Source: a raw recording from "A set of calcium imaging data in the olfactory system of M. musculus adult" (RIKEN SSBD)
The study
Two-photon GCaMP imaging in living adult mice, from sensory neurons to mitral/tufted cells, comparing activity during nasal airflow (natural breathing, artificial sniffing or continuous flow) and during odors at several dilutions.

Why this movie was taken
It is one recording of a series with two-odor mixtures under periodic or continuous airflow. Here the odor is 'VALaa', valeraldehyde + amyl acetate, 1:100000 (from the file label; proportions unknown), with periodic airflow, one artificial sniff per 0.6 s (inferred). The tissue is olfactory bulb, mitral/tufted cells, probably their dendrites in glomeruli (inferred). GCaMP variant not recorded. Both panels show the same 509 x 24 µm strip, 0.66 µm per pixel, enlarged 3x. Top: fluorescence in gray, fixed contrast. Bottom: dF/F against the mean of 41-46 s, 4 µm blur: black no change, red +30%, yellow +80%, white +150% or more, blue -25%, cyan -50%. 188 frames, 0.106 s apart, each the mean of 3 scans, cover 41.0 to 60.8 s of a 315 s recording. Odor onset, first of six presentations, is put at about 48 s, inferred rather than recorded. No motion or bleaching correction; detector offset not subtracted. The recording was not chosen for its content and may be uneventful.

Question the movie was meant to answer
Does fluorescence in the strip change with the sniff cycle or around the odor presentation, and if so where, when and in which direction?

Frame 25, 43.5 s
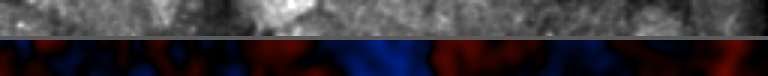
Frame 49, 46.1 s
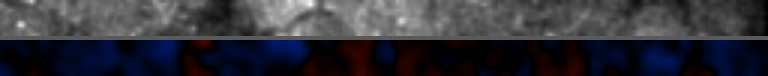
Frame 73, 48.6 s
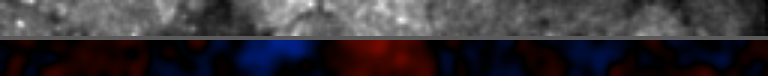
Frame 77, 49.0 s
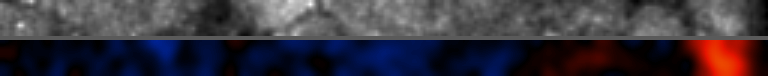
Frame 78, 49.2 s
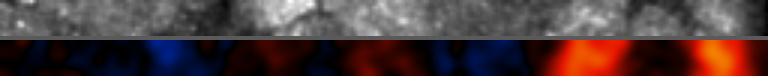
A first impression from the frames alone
Different strands of one glomerulus seem to light up in the weak isolated events and the odor response. Frames: near 43.5 s the rise is a narrow oblique streak leaning one way; at 49.0 to 49.2 s most of the zone brightens; at 51.2 s the rise is a band leaning the other way, with a matching bright strand in the fluorescence. The notes treat the glomerulus as one unit. Inference: the weak events may be the tuft of one or a few mitral or tufted cells, or of a juxtaglomerular cell, while odor recruits the whole glomerulus. If so, they are cell-specific events rather than weak versions of the odor response. The blur and few pixels limit confidence.

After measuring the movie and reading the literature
Some weak flashes favour one strand
In one odor-responsive patch of a mouse olfactory bulb, 4 of 9 weak calcium flashes outside the odor response had a clearly different spatial pattern from that response, favouring one strand, as if a few cells were active on their own; the other 5 could be small copies of the odor response.

The limits come first. The 43.4 s streak, one of the two weak events the reader named, is not securely different from the odor response, and the pattern holds clearly in 4 of 9 weak events, from two of four movies of apparently one field in one animal.

A glomerulus contains tufts of several sister mitral and tufted cells. If one fires alone, a small rise should light only its strands. I tested this in the end zone on the gray fluorescence at native resolution.

The geometry is as reported: a narrow '/' streak at frames 23-25, a '\' band at 97-99, and most of the zone during odor. The two weak events differ in the right strand's share of stalk plus right signal, 0.32 (99% 0.20-0.44) and 0.62 (0.52-0.71), against 0.35 in odor.

I then detected weak rises by a fixed threshold and fitted each with its own movie's odor map, gain and shift, using second odor pulses as controls. Four events leave 3.5 to 4.6 times the null residual: all three in movie 19 and frame 97 of movie 20. The controls leave 0.4 to 2.4. The remaining five leave 1.5 to 2.4 and could be weak odor copies. The test over-rejects, since two of four controls reach p < 0.05, so only the margin over the worst control is used. Parts learned on movies 17-19 alone also separate frames 97-99 from 23-25 at three and four parts, less clearly at two.

Movement is an unlikely cause: neighbouring structures shift by at most 0.5 µm, whereas sliding the odor map onto the distinct events needs 5-10 µm and still fits incompletely. A local depth change is not directly excluded. Averaging three scans and light smoothing could merge strands but would not by themselves create them; saturation is absent.

What is seen is that some weak events favour the right strand while odor has a stable pattern (pulse-to-pulse r 0.94-0.96). That these are single mitral/tufted cells is inferred. Since all four distinct events are right-rich, a second glomerulus or a juxtaglomerular process at that edge explains them almost as well. Cell type, cell number and sniff dependence are untested.

The source paper was not available. The nearest work I opened, PMC6597857, shows that sister tufted cells of a mouse glomerulus differ in timing; PMC8270923 cites spontaneous activity as a way to separate mitral dendrites in Xenopus. What remains is a modest example in adult mouse neuropil: some small glomerular rises are not scaled-down odor responses.

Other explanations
1. Two adjoining glomeruli, or a juxtaglomerular/overlying process on the right, cross this zone: all four distinct events are right-rich, so one extra element at the right edge would explain them without several sister cells. Not tested; about 22%.
2. Branch-local events in one cell: not separable; about 6%.
3. Noise: cannot readily give ratios 3.5-4.6 (null maximum 1.8-2.0), but remains possible for the other 5 events as shape evidence; about 3% for the four.
4. Tissue or depth shift: neighbours move at most 0.5 µm. Against this dismissal: sliding the odor map raises the match for the distinct events (0.67 to 0.81, 0.56 to 0.75, 0.35 to 0.64, 0.31 to 0.64), but needs 2.5-5 px (5-10 µm), the last two at the search limit. A local depth change is not directly excluded; about 5%.
5. Sensory-axon subgroups driving local calcium, or mislabelled cell class: not tested; about 4%.

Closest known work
Nearest opened: PMC6597857 (passages), mouse: sister superficial tufted cells of one glomerulus differ in inhalation-linked timing, imaged as somata. Same principle; here weak rises within glomerular neuropil. Left as new: only a few right-strand-rich events in one zone of one animal.

PMC8270923 (opened, passages), Xenopus larva: cites correlated spontaneous calcium activity along mitral dendrites used to separate mitral cells; itself finds axon subgroups within glomeruli. Closest method precedent; different species, original not found.
PMC5890244 (opened, passages), mouse: sister M/T cells diverge for most ligands and agree for the strongest; electrophysiology.
PMC8059884 (opened, passages): spontaneous transients in M/T tufts, treated per glomerulus in the passages seen.
PMC13116878 (opened, passages): basal activity differs between glomeruli.
PMC6175855 (opened, passages): few mitral cells respond when one glomerulus is driven.
PMC6265328 (abstract only): sensory-axon odor microdomains within glomeruli, rare in OMP+/- mice.

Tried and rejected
Withdrawn from my first version: repetition in 3 of 3 movies, and the claim that the 43.4 s event is distinct from odor. An earlier residual test had rejected an odor copy for it narrowly (8,681 against null maximum 7,433), but with no odor-pulse control; with controls it ties the worst.

Other results against: whole-map correlation with an odor-shaped null does not separate the weak events. Single stalk events in movie 20 overlap odor in upper-left share or equal it; f97-99 has the odor's upper-left share (0.28 against 0.27). Rest-of-strip deviation at f97-99 slightly exceeds its 95% level at columns 140-178 (6.72 against 6.58), and image match there is 0.92 against a quiet minimum 0.93; a neighbouring glomerulus was dim at the time, which may be the cause but was not tested. Sniff phase of listed events scatters over 0.02-0.44 s of 0.6 s, without a sniff trace.

Processing: frames are means of 3 scans (0.1 s) with light smoothing and 8-bit display; one optical plane, 24 µm high. Averaging can merge events but would not by itself create differing fixed strands; smoothing correlates neighbouring pixels and was kept in the noise by using real quiet windows. The excerpt is 20 of 315 s, so event counts are not rates. The dF/F panel's blur was not used.

